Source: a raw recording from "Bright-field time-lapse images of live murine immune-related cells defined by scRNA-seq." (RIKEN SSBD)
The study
The depositors filmed single live mouse cells, then isolated each with an automated cell picker and profiled it by single-cell RNA sequencing, which gave its type. One set covers three cell lines (T cell, leukemia, hematopoietic progenitor), the other primary blood mononuclear cells.

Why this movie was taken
It is one of many recordings pairing a cell's appearance over time with its sequencing-defined type. This cell was assigned to the leukemia line; the three lines were imaged as a mixture (inferred from the file name). Greyscale transmitted light, one focal plane, Nikon Ti2-E, 20x; no fluorescent marker, and brightness is optical contrast that depends on focus. 30 frames, 1 min apart, 0 to 29 min. The field is a 32 x 32 µm crop, enlarged 4x from 100 x 100 px (0.08 µm per pixel as shown), with one fixed contrast. The crop appears re-centred on the cell in each frame (inferred), so travel cannot be read and surrounding objects may shift. Any other cell in view is of unknown type. No treatment or stimulus is recorded; medium, temperature and substrate are unknown. The movie was not chosen for an event and may be uneventful.

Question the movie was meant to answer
What do the shape, outline and internal bright-field texture of this cell look like over 29 min, and do they change?

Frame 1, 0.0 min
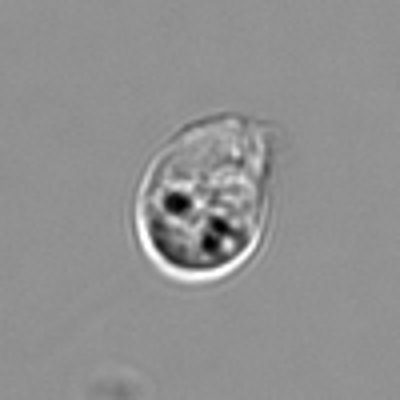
This is a single living mouse leukemia-line cell, identified by its transcriptome after filming. A cell like this has a nucleus that usually fills much of its volume, surrounded by cytoplasm with mitochondria, vesicles and sometimes lipid droplets. Under the membrane lies an actin-myosin cortex. In other leukocytes, even cortical tension keeps the cell round, while local actin assembly at one side and contraction at the other polarise it. With no stimulus recorded, the movie asks how much the cell reshapes itself and rearranges its contents over 29 min.

The cell is already asymmetric, about 10 by 13 µm. One end is smoothly rounded with a strong refractile rim, as expected of a thick, tense cell body. From it a very faint, straight strand runs away across the dish for at least 10 µm. It is probably a membrane tether or retraction fibre, which would make this end the rear, although a mark on the dish could look the same in one frame. The other end tapers to a blunt corner with a faint edge and fine folds, so it is probably thinner and may be a protruding lamella.

Three dense-looking bodies, roughly 1.5 to 2 µm across, lie in the thicker half. They could be lipid droplets, vacuoles or large lysosomes, because their darkness depends on focus. No nuclear boundary is clear; the smoother region toward the tapered end may be part of the nucleus or just thin cytoplasm. The continuous outline, without blebs, suggests an intact cell.

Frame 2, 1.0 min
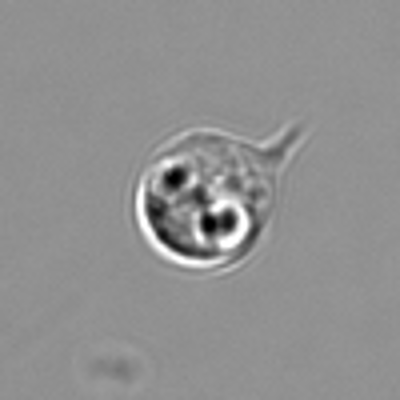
The cell body has rounded up within a minute, and its broad tapered end has given way to a thin process about 4 µm long, leaving a nearly circular body about 11 µm across. Actomyosin contraction of the cortex probably drew the wide, thin region in, since its crest has retreated by about 3 µm. The process was not simply left behind where the corner stood: measured against a blurred object lying beyond the cell, and if that object is stationary, the tip ends nearly 3 µm farther out and to one side, while the rounded end moves less than 1 µm. That favours some active outgrowth, or an existing strand swinging outward, over a passive retraction tail.

The three dense bodies persist, so they are discrete inclusions. The close pair has turned to lie side by side, probably carried by cytoplasmic flow or rotation of the body. Its bright surround is new, but a focus shift could produce that, so it does not establish a new vacuole.

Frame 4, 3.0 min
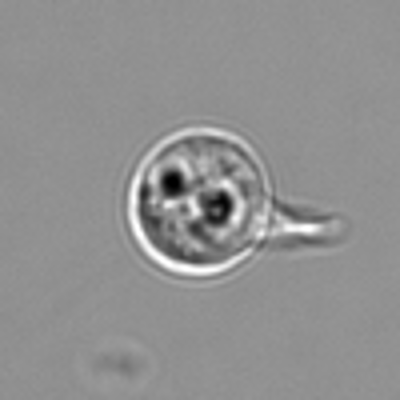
The cell reabsorbs its first process and makes another at a different site, so the site of protrusion is unstable. By 2 min the process has gone, leaving a broad shoulder on that side. A minute later the body is round, about 11 µm across, with a blunt process about 6 µm long roughly 40 to 50 degrees around the rim. The lone dense body keeps its place, so rotation of the whole cell probably did not carry the old process there.

The new tip lies about 5 µm beyond the 2-min outline. If the nearby blurred object is stationary, the body shifted about 1.5 µm the other way, toward its rounded end, so the process grew outward and was not left by a body moving off. Local actin assembly or cytoplasm pressed through a weak patch of cortex could drive this; swinging of the first process through an unfocused plane is also possible.

The paired inclusions now overlap near the cell centre; stacking in depth would explain this without fusion.

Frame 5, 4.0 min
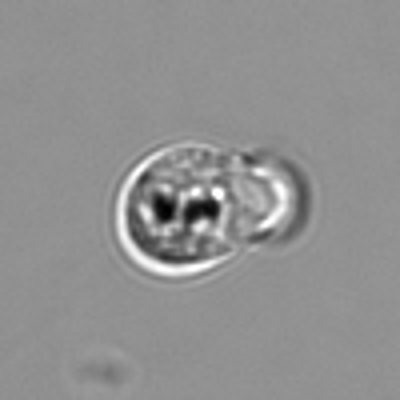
The cell replaces its narrow process with a broad, rounded lobe on the same side, most simply by pushing cytoplasm into it. The lobe is about 7 µm wide and reaches about 5 µm past the body, while the body's outline has drawn in on that side. If the blurred object is stationary, the opposite rim barely moved and the tip pulled back 1 to 2 µm, so the protrusion swelled sideways rather than lengthened.

Cortical contraction could raise internal pressure and inflate a weak patch, as in bleb-driven leukocytes; a thick actin-filled lobe or the old process folding back would look similar. The lobe is smoother than the body and holds no dense inclusions, so large contents have probably stayed behind a broad neck. Its reversed rim contrast suggests that it sits at another height, perhaps off the substrate.

The lone inclusion has shifted by a little over 1 µm, and the central pair spreads into a 3 µm band, supporting stacking over fusion at 3 min.

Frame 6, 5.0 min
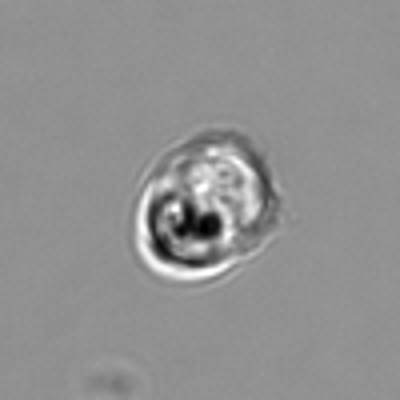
The cell draws its lobe back into the body and broadens over the same side, so the neck disappears. The whole cell shortens from about 15.5 to 13 µm. If the blurred object is stationary, the lobe tip retreated nearly 3 µm while the adjacent flank bulged about 2 µm outward, so cytoplasm was probably redistributed sideways as well as pulled back.

This fits a pressure-driven lobe that regained a contractile cortex: in other cells, blebs retract over a minute or two once actin and myosin reassemble beneath the membrane. The former lobe now has a dim, uneven margin with a small corner, perhaps slack membrane folding or a thin actin ruffle. Small granules appear where the lobe was smooth; contents may have mixed in as the neck opened, or the region came closer to focus.

The lone inclusion moved about 1 µm to meet the central pair. Their images touch, which does not show fusion, and the cluster remains in the rounded, strongly refractile half.

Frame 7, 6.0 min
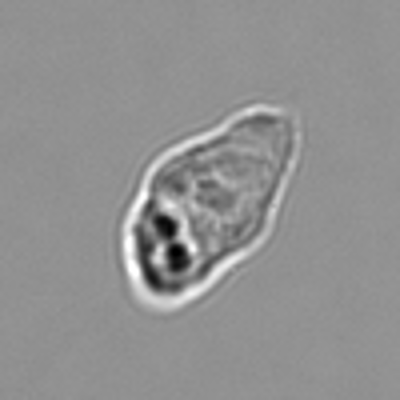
The cell elongates along one axis, from about 13 to 19 µm, so the contraction at 5 min was only a brief pause. The dim, folded side now extends as a broad taper that merges into the body without a neck. This looks more like whole-cell polarisation than another isolated bleb; in other leukocytes, actin assembly or cortical flow at one end with myosin contraction at the other gives such shapes. The blurred reference object has left the field, so travel cannot be read. The faint strand seen at the start is barely visible but still runs on the same bearing from the rounded end, so that end is probably the rear and the taper the front.

The projected area grows by roughly 40%, and interior contrast falls away from the rounded end. The cell has probably flattened and spread its volume, although a focus change could also soften the contrast and broaden the outline.

The dense bodies separate into two dark masses, the lower one apparently double, so their contact at 5 min was not complete fusion. They stay in the rounded end, behind a shallow waist, possibly kept there by the nucleus. The mottled middle may be that nucleus, but no envelope is visible.

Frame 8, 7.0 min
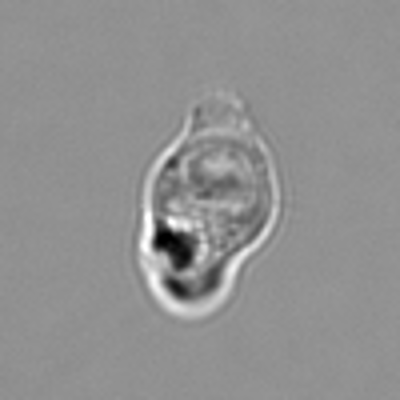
The cell stays elongated, at about 18 to 19 µm, and now has three parts: a thin cap, a broad body and a knob-like end. This strengthens the whole-cell polarisation reading. The cap extends about 3 µm beyond a curved line across its base and has a faint, uneven margin. It could be a bleb that has lifted off the old cortex, or a thin actin-rich lamella with the line marking where the thick body begins.

At the other end, the flanks pinch in to form a strongly refractile knob about 6 µm wide, probably through actomyosin contraction. It resembles a leukocyte uropod, so the cap is probably the front, but re-centring hides any travel.

A rounded contour, about 6 µm across, now lies behind the cap, making the nucleus a stronger candidate there. The dense inclusions crowd into one irregular mass near the waist, with fine granules between them and this contour. Squeezing could explain the contact without fusion, since they have separated before.

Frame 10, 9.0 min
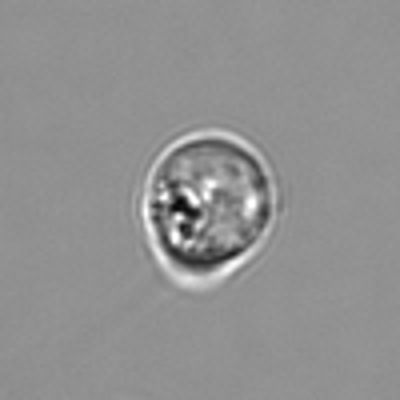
The cell swells its thin cap into a thick lobe, then pulls it in within a minute and rounds up, so the elongation it held from 6 to 8 min was transient. At 8 min the cap is about 7 µm wide with a strong refractile rim, and only a faint line remains across its base. This favours a pressure-filled, bleb-like lobe over the flat lamella I considered at 7 min, although lifting off the substrate could add to the rim contrast. The opposite knob meanwhile loses its sharp waist, so the waist was probably a passing constriction rather than the neck of a stable uropod.

By 9 min the cell has shortened from about 19 to 13 µm, and its sharper interior contrast suggests a thicker body. Renewed cortical contraction, perhaps with loss of adhesion at the front, would do this. A blunt bulge remains at the former knob end, and the faint straight strand leaves from its flank. The strand may be a tether that holds this side of the membrane out while the rest rounds, so the end keeps some rear identity after the uropod-like shape is lost.

The dense inclusions separate again but stay along the same flank. The rounded contour becomes a smaller arc at 8 min and is unclear at 9 min, so its identity as the nucleus remains unproven.

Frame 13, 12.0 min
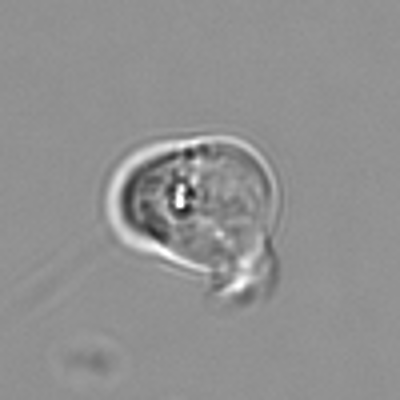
The cell runs another cycle of protrusion, withdrawal and protrusion at a new site while a strand at its rear becomes plain. At 10 min it has a pointed corner with a thin, folded strand about 3 µm long. By 11 min it has drawn this in and is nearly round, about 12 µm across. A minute later it elongates to about 16 µm and forms a crumpled protrusion roughly 5 µm wide, well around the rim from the corner. Its folds and lack of a smooth rim suggest an actin-rich ruffle or slack membrane gathered by contraction, rather than an inflated bleb.

The rear strand leaves the inclusion-rich, strongly refractile side and runs straight for 10 µm or more out of view. It is strongest at the rim at 11 min and at 12 min farther out. This is probably a membrane tether or retraction fibre stuck to the dish; another leukemia-line cell from this dataset trails a similar one from its uropod. In rolling neutrophils, tethers of this length bear load (PMC4928115), but no flow is recorded here and tension cannot be read. Both protrusions arise away from the strand, so the cell may keep a loose, anchored polarity while the active site wanders.

The inclusions now show a bright core with a dark surround. A change in their height or in focus would reverse contrast this way, so it shows no new organelle. The ring about 5 µm wide at 10 min is lost by 11 min, making it weak evidence for a nucleus; the thick cone behind the corner could act as a lens.

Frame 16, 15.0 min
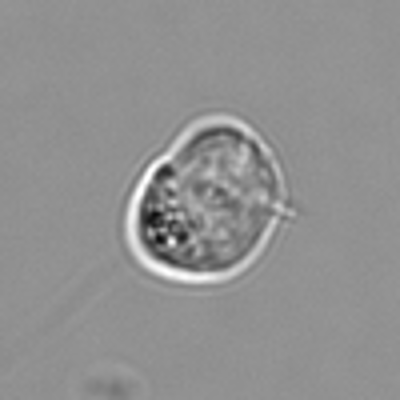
The cell keeps its active side opposite the inclusions and the rear strand for about three minutes, then pushes out a second flank. By 13 min the crumpled protrusion has given way to a bent, fin-like fold about 40 degrees farther round the rim, so it either swung there or was replaced. At 14 min a faint sheet reaches nearly 3 µm past the rim. So little optical contrast suggests a thin lamella, favouring actin-driven spreading or ruffling over a pressurised bleb. By 15 min only a strand about 1.5 µm long remains at the front, probably the withdrawn sheet. The rear strand kinks beside the cell at 13 min and is straight again at 14 min, which suits a flexible fibre attached to the cell better than a scratch on the dish.

As the front draws in, a broad lobe swells about 3 µm from the neighbouring flank within the last minute, if the blurred object is stationary. Its thick rim and the notch at its base suggest pressure-driven outflow, so the cell probably uses both modes of protrusion.

The inclusions now resolve into many spots of 1 µm or less, so my "three dense bodies" were perhaps clusters of vesicles or droplets, although focus contributes. They crowd against the stable rounded end, possibly displaced by a nucleus in the paler remainder.

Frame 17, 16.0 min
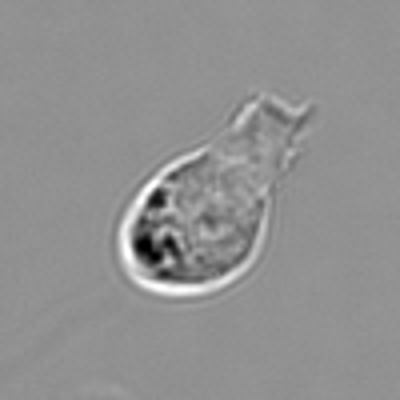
The cell repolarises, turning the broad lobe on its flank into a single protrusion opposite the inclusions and lengthening from about 14 to 20 µm. The notch and thick rim that marked the lobe are gone, so its contents have probably flowed back or onward into the new extension, which is about 5 µm wide and 6 µm long. The body's refractile rim fades where the extension begins, suggesting a thin structure with a wide, open base. Its ragged sides and forked end point to an actin-rich ruffling lamella rather than another smooth bleb, though slack membrane being gathered would look similar.

If the blurred object is stationary, the rounded end hardly moved while the tip advanced about 5 µm, which favours outgrowth over tail retraction.

The inclusions stay in the rounded end, a consistent candidate rear. They merge optically into a few dark masses again, so the many spots at 15 min partly reflected height or focus.

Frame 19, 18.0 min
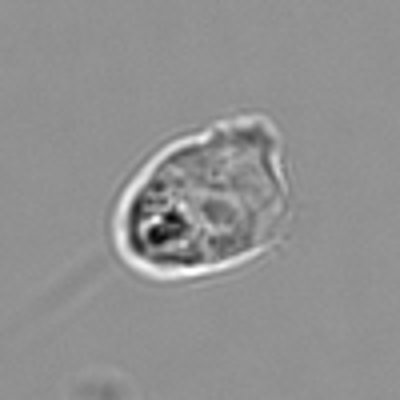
The cell takes back its new extension without travelling, so this polarisation was not a completed step. By 17 min the sheet has collapsed to two strands about 2 to 3 µm long, while the thick body elongates into its base and narrows. Mild squeezing of the rear could drive this: its flank is slightly indented and the inclusions sit farther from the rear rim. By 18 min the strands are gone and the cell ends in a broad, folded front, with a faint sheet at one corner; slack membrane and renewed actin ruffling would both fit. If the blurred object is stationary, the tip has retreated about 4 µm while the rear barely moved, so the front probably lacked firm adhesion.

The inclusions stay rearward. A darker spot in the paler region, suggested since 16 min, now has a pale ring about 4 µm across. It may be a vacuole or a nucleolus with its surroundings; focus alone could sharpen it.

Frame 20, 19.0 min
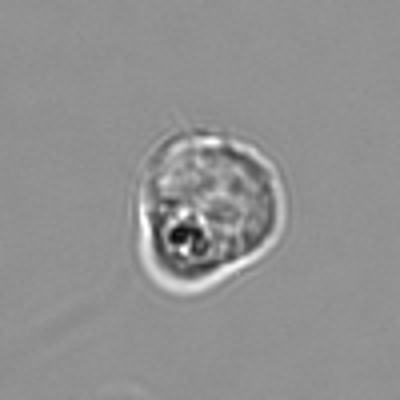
The cell finishes withdrawing its folded front and rounds up to about 12 by 13 µm, while a new active site appears on one flank. The former front is now a smooth arc with a continuous refractile rim, so its slack membrane has probably been taken up as cortical tension recovered. If the blurred object is stationary, that side retreated about 2 to 3 µm and the rear hardly moved, while the flank bulged about 2 µm outward; some cytoplasm was probably pushed sideways, as at 5 min. The rear strand, dark and straight up to the rim at 18 min, now bends where it nears the cell, so it probably follows its attachment point as the rear changes shape.

On the bulging flank, a faint crescent about 1 µm wide lies outside a brighter inner arc. It could be an early bleb lifting off the cortex or a thin lamella. A fine strand about 2 µm long beside it may be a filopodium or retraction fibre.

Shallow bends set off the inclusion-filled rear as a blunt lobe, probably mild constriction. The ringed spot persists but is flatter, favouring a real, deformable structure over a focus effect, without identifying it.

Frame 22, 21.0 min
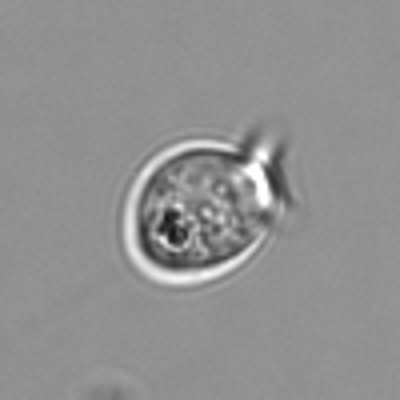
The cell abandons the flank crescent seen at 19 min and polarises again opposite its inclusions. By 20 min that flank has a smooth refractile rim and its strand has gone, while the cell stretches to about 18 µm with a tapered new protrusion. A narrow refractile ridge about 5 µm long runs to the tip beside a faint, thin margin, as if an actin-rich lamella had folded or gathered under tension.

By 21 min the body has contracted into a smooth ovoid and the ridge lies across its end, with blurred strands beyond it. The folded membrane has probably swung or buckled out of the focal plane instead of gripping the substrate; a fresh ruffle replacing the ridge would look similar. If the blurred object is stationary, the rear hardly moved, so this is another unproductive extension.

The inclusions scatter into small spots, then regroup optically at the rear. The ringed spot is no longer recognisable, weakening my case for a persistent structure.

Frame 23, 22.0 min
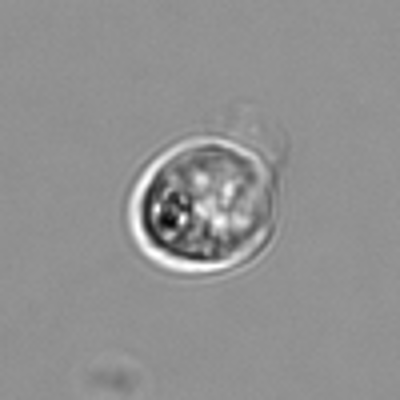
The cell finishes withdrawing this protrusion and rounds up to about 11 by 12 µm, as it did at 11 and 19 min. The bright ridge has gone, leaving a faint, crumpled veil up to about 3 µm beyond the rim. If the blurred object is stationary, the veil ends close to where the strands did at 21 min, while the neighbouring flank has drawn in by 1 to 1.5 µm and the rear has barely moved. Cortical contraction has probably pulled the thick cytoplasm out of the protrusion, leaving thin membrane that is slack or weakly attached. A new, very thin lamella would look similar.

The front rim stays weaker than the rear rim, and a doubled outline runs along one side of the front, so that edge may be thinner or at another height. The inclusions still sit rearward, but their mass breaks into small dark and bright spots, and about five bright spots appear across the middle. Rounding could have changed the heights of existing vesicles, or focus may have shifted; new vacuoles are not established.

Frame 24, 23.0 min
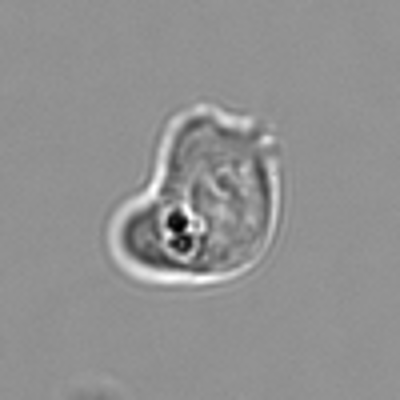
The cell leaves its rounded state within a minute, swelling a broad front toward the former veil while a one-sided furrow sets off its rear. If the blurred object is stationary, the front has advanced by about 1.5 µm on one side and nearly 5 µm at its crest, and the rear rim has barely moved. The flank between them has sunk inward by roughly 2 µm, so the rear lobe was probably carved out by local actomyosin contraction rather than pushed out. That contraction could also have driven cytoplasm forward. Because the veil is gone and thick cytoplasm fills its place, it may have served as spare membrane. The wavy front, with a broken rim and a bead at one corner, suggests folds not yet smoothed out.

The inclusions shift about 2 µm forward to the mouth of the lobe, resolving into two dark bodies and a small ringed one. Smooth cytoplasm now lies behind them, so they are not fixed to the rear cortex. The bright spots of 22 min have faded, which favours height or focus over new vacuoles.

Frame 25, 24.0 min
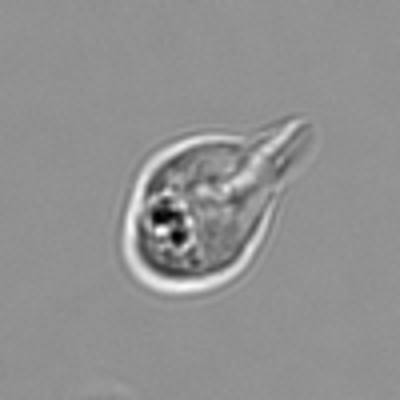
The cell narrows its broad front into a tapering process and releases the furrow behind it, so the rear lobe of 23 min was a passing constriction. If the blurred object is stationary, the rear rim stays put, the furrowed flank swells out by 2 to 3 µm, and both sides of the front draw in by about 2 µm while its tip advances nearly 3 µm. Cytoplasm has probably flowed back as contraction shifted from the furrow to the front.

The process reaches about 5 µm beyond the body. Its faint margins and refractile ridge resemble those at 20 min, so the wavy front's spare membrane has probably been gathered into a fold. The ridge continues several micrometres across the body, suggesting a surface fold overlying it, although an internal cytoskeletal bundle is possible.

The inclusions shift about 2 µm toward the refilled flank, consistent with being carried by that flow. Their changed grouping may reflect height or focus.

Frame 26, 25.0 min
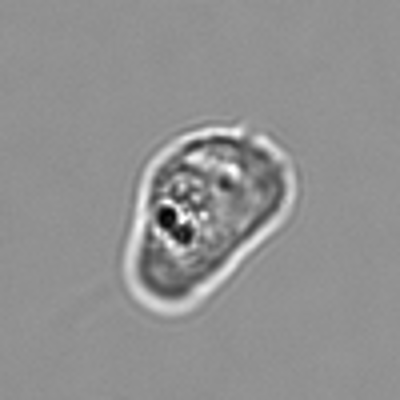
The cell takes its narrow process into a broad, rounded front and narrows its opposite end into a lobe about 6 µm wide. The fold has gone, and most of the front now has a strong refractile rim, so cytoplasm has probably filled it and taken up the spare membrane. A gap in the rim, near where one side of the process met the body, may be a remaining fold.

Both rear flanks have straightened or sunk slightly, and the rear rim lies about 2 µm farther from the dense inclusions. Actomyosin contraction around the waist could squeeze cytoplasm both ways. The blurred object has left the field, so I cannot separate rear extension from movement of the inclusions within the cell.

Smooth cytoplasm again lies behind the inclusions, as at 23 min, so this cell's rear can be reshaped without carrying them along. Two dark bodies stay paired while small granules spread forward. A separate dark spot near the front, about 1 µm across, could be the earlier ringed structure or a remnant of the fold.

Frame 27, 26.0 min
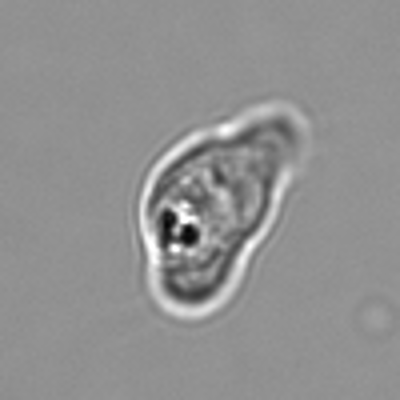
The cell polarises again opposite its inclusions, pushing a blunt lobe about 5 to 6 µm wide out of its broad front and lengthening from about 16 to 19 µm. The lobe emerges where the rim was interrupted at 25 min, so that gap probably marked slack membrane or weak cortex that gave way. Measured from the inclusions, the tip has advanced about 3 µm while the flank beside it has drawn in by about 1 µm. Contraction there, and at the waist that now indents both sides of the rear, could have driven cytoplasm forward. The smooth, blunt outline favours pressure-driven outflow, but the soft, partly missing rim would also fit a thin, actin-rich front or a tip lifted out of focus.

A dark arc now crosses the mouth of the rear lobe, perhaps a surface fold or an organelle boundary. The inclusions stay in front of it, but one dark body now looks elongated or double. The front spot has become a short streak, so a fold is more likely than a round vesicle.

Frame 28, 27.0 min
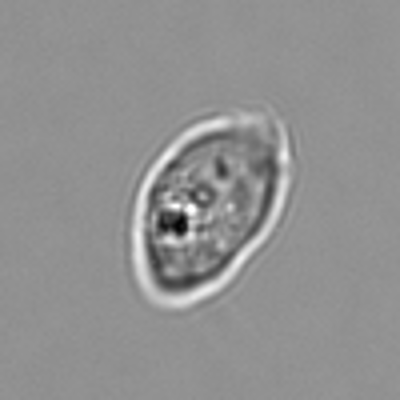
The cell takes back much of its front lobe and releases its rear waist, becoming a smoother oval. It shortens from about 19 to 17 or 18 µm, with the tip about 2 µm nearer the inclusions. Both sides of the waist fill out by about 1 µm, leaving one shallow dent. Probably the waist's cortex relaxed as the front's contracted, letting cytoplasm flow back. The blurred object is out of view, so travel is unknown. The tip's pale, broken rim and faint doubled margin suggest leftover slack membrane, though a thin lamella or tilt out of focus is possible.

The arc across the rear is gone, favouring a fold that opened with the waist. The front streak persists as a distinct body despite the smoothing, so my fold reading there weakens; an organelle or nuclear feature is now more likely. The dark inclusions close up optically, without showing fusion. A ring about 2 µm across appears beside them, probably a vesicle brought into focus; new formation is not established.

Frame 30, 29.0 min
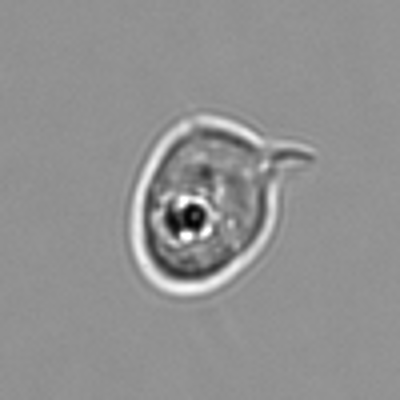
The cell ends the recording as it began, recycling one protrusion and making another. By 28 min it has swept the slack-looking tip into a broad, strongly refractile front with two blunt corners, while a notch on one flank sets off the rear as a lobe. Probably this is renewed local contraction pushing cytoplasm forward. By 29 min the notch has gone, the body has rounded to about 12 by 14 to 15 µm, and a curved process about 4 µm long leaves the front. Measured from the inclusions, its tip lies about 3 µm beyond the 28-min edge. This favours outgrowth over a corner left behind, though gathered membrane swinging into view could look similar.

Faint strands still leave the rear, but from its other flank and on a bearing about 70 degrees from the earlier one, so the cell may have gained new anchoring fibres or its old one may have swung. The front streak persists as a dark spot, supporting an internal body, but the 2 µm ring is lost. The paired inclusions close up and one gains a bright centre, probably through height or focus.

Over 29 min the cell repeatedly changes shape but keeps its inclusions mostly rearward, beside the strand. Whenever the blurred object was in view, to 24 min, and if it is stationary, the rear stayed within about 2 µm along the strand's line and the body ended about 1 µm from where it began. The cell is therefore polarised and active but gained almost no ground.

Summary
This leukemia-line cell repeatedly breaks and restores its round shape, probably as local actin assembly, cortical contraction and internal pressure shift around its surface, while its rear holds still. It starts tapered, rounds by 1 min, and makes processes at two sites by 3 min. A smooth lobe swells at 4 min and is reabsorbed at 5 min. From 6 to 8 min the cell elongates to 18–19 µm, then rounds at 9 min. Folded or sheet-like protrusions follow at 12–14 min, a thick flank lobe at 15 min and a ragged extension at 16 min. It rounds again by 19 min and extends at 20 min, then rounds by 22 min. At 23 min a furrow carves out a rear lobe as the front swells; further lobes and waists form and relax until a curved process leaves a rounded body at 29 min. Dense inclusions regroup, usually in the half opposite the active front. A faint strand, probably a membrane tether or retraction fibre, runs from that inclusion-rich side on a nearly constant bearing until about 25 min; fainter strands leave the other rear flank at the end. Most protrusions are withdrawn within one to three minutes. If the blurred object nearby is stationary, the front edge ranged over about 7 µm along the strand's axis while the rear stayed within 2 µm, so the protrusions gained almost no ground. Weak front adhesion, a tethered rear, or self-limiting protrusion could each explain this; in neutrophil-like HL-60 cells, local negative feedback on Rac acts at the front (PMC10553818).

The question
The shape and outline clearly change, between nearly round (11, 19, 22 min), elongated (6–8, 16, 26 min) and furrowed (23 min). Projected area rises by about 40% between 5 and 6 min, so the cell probably also flattens. The rim is mostly smooth and refractile but becomes thin, folded or broken at many fronts (12–16, 20–27 min). The texture is a paler, mottled region with a few strongly contrasting inclusions, which move and regroup throughout. The movie answers the shape question clearly and the texture question only partly, because one focal plane cannot separate changed organelles from changed height. It does not identify the inclusions, nucleus or strand, or show which features distinguish leukemia cells from the other lines. Travel can be read only against the blurred object, which suggests a net shift of about 1 µm by 24 min.

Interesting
First, protrusions mostly return to the side opposite both the inclusions and the rear strand, without a recorded stimulus. The strand may anchor the rear and help set the axis, or it may simply be left by a rear that polarity already fixed; flow could align both. Another leukemia-line cell in the dataset also has a strand at its tail and an active front opposite. Confidence is high that a strand is there, moderate for the pattern and low for the cause. Cutting the strand, with membrane, nucleus and centrosome labelled and flow controlled, would test it.

Second, smooth lobes alternate with thin, folded fronts, so the cell may mix pressure-driven and actin-driven protrusion and store slack membrane between them. Confidence is moderate for the two forms and low for the mechanisms. Fast imaging of F-actin and membrane, with myosin II or Arp2/3 inhibited, would separate them.

Third, the inclusions stay loosely clustered yet detach from the rear cortex, with smooth cytoplasm behind them at 23 and 25 min. Flow or the nucleus may position them, or a cytoskeletal link may hold them together. Confidence is moderate for movement and low for cause. Lipid-droplet, lysosome and nuclear dyes in z-stacks, with microtubules depolymerised, would test this.

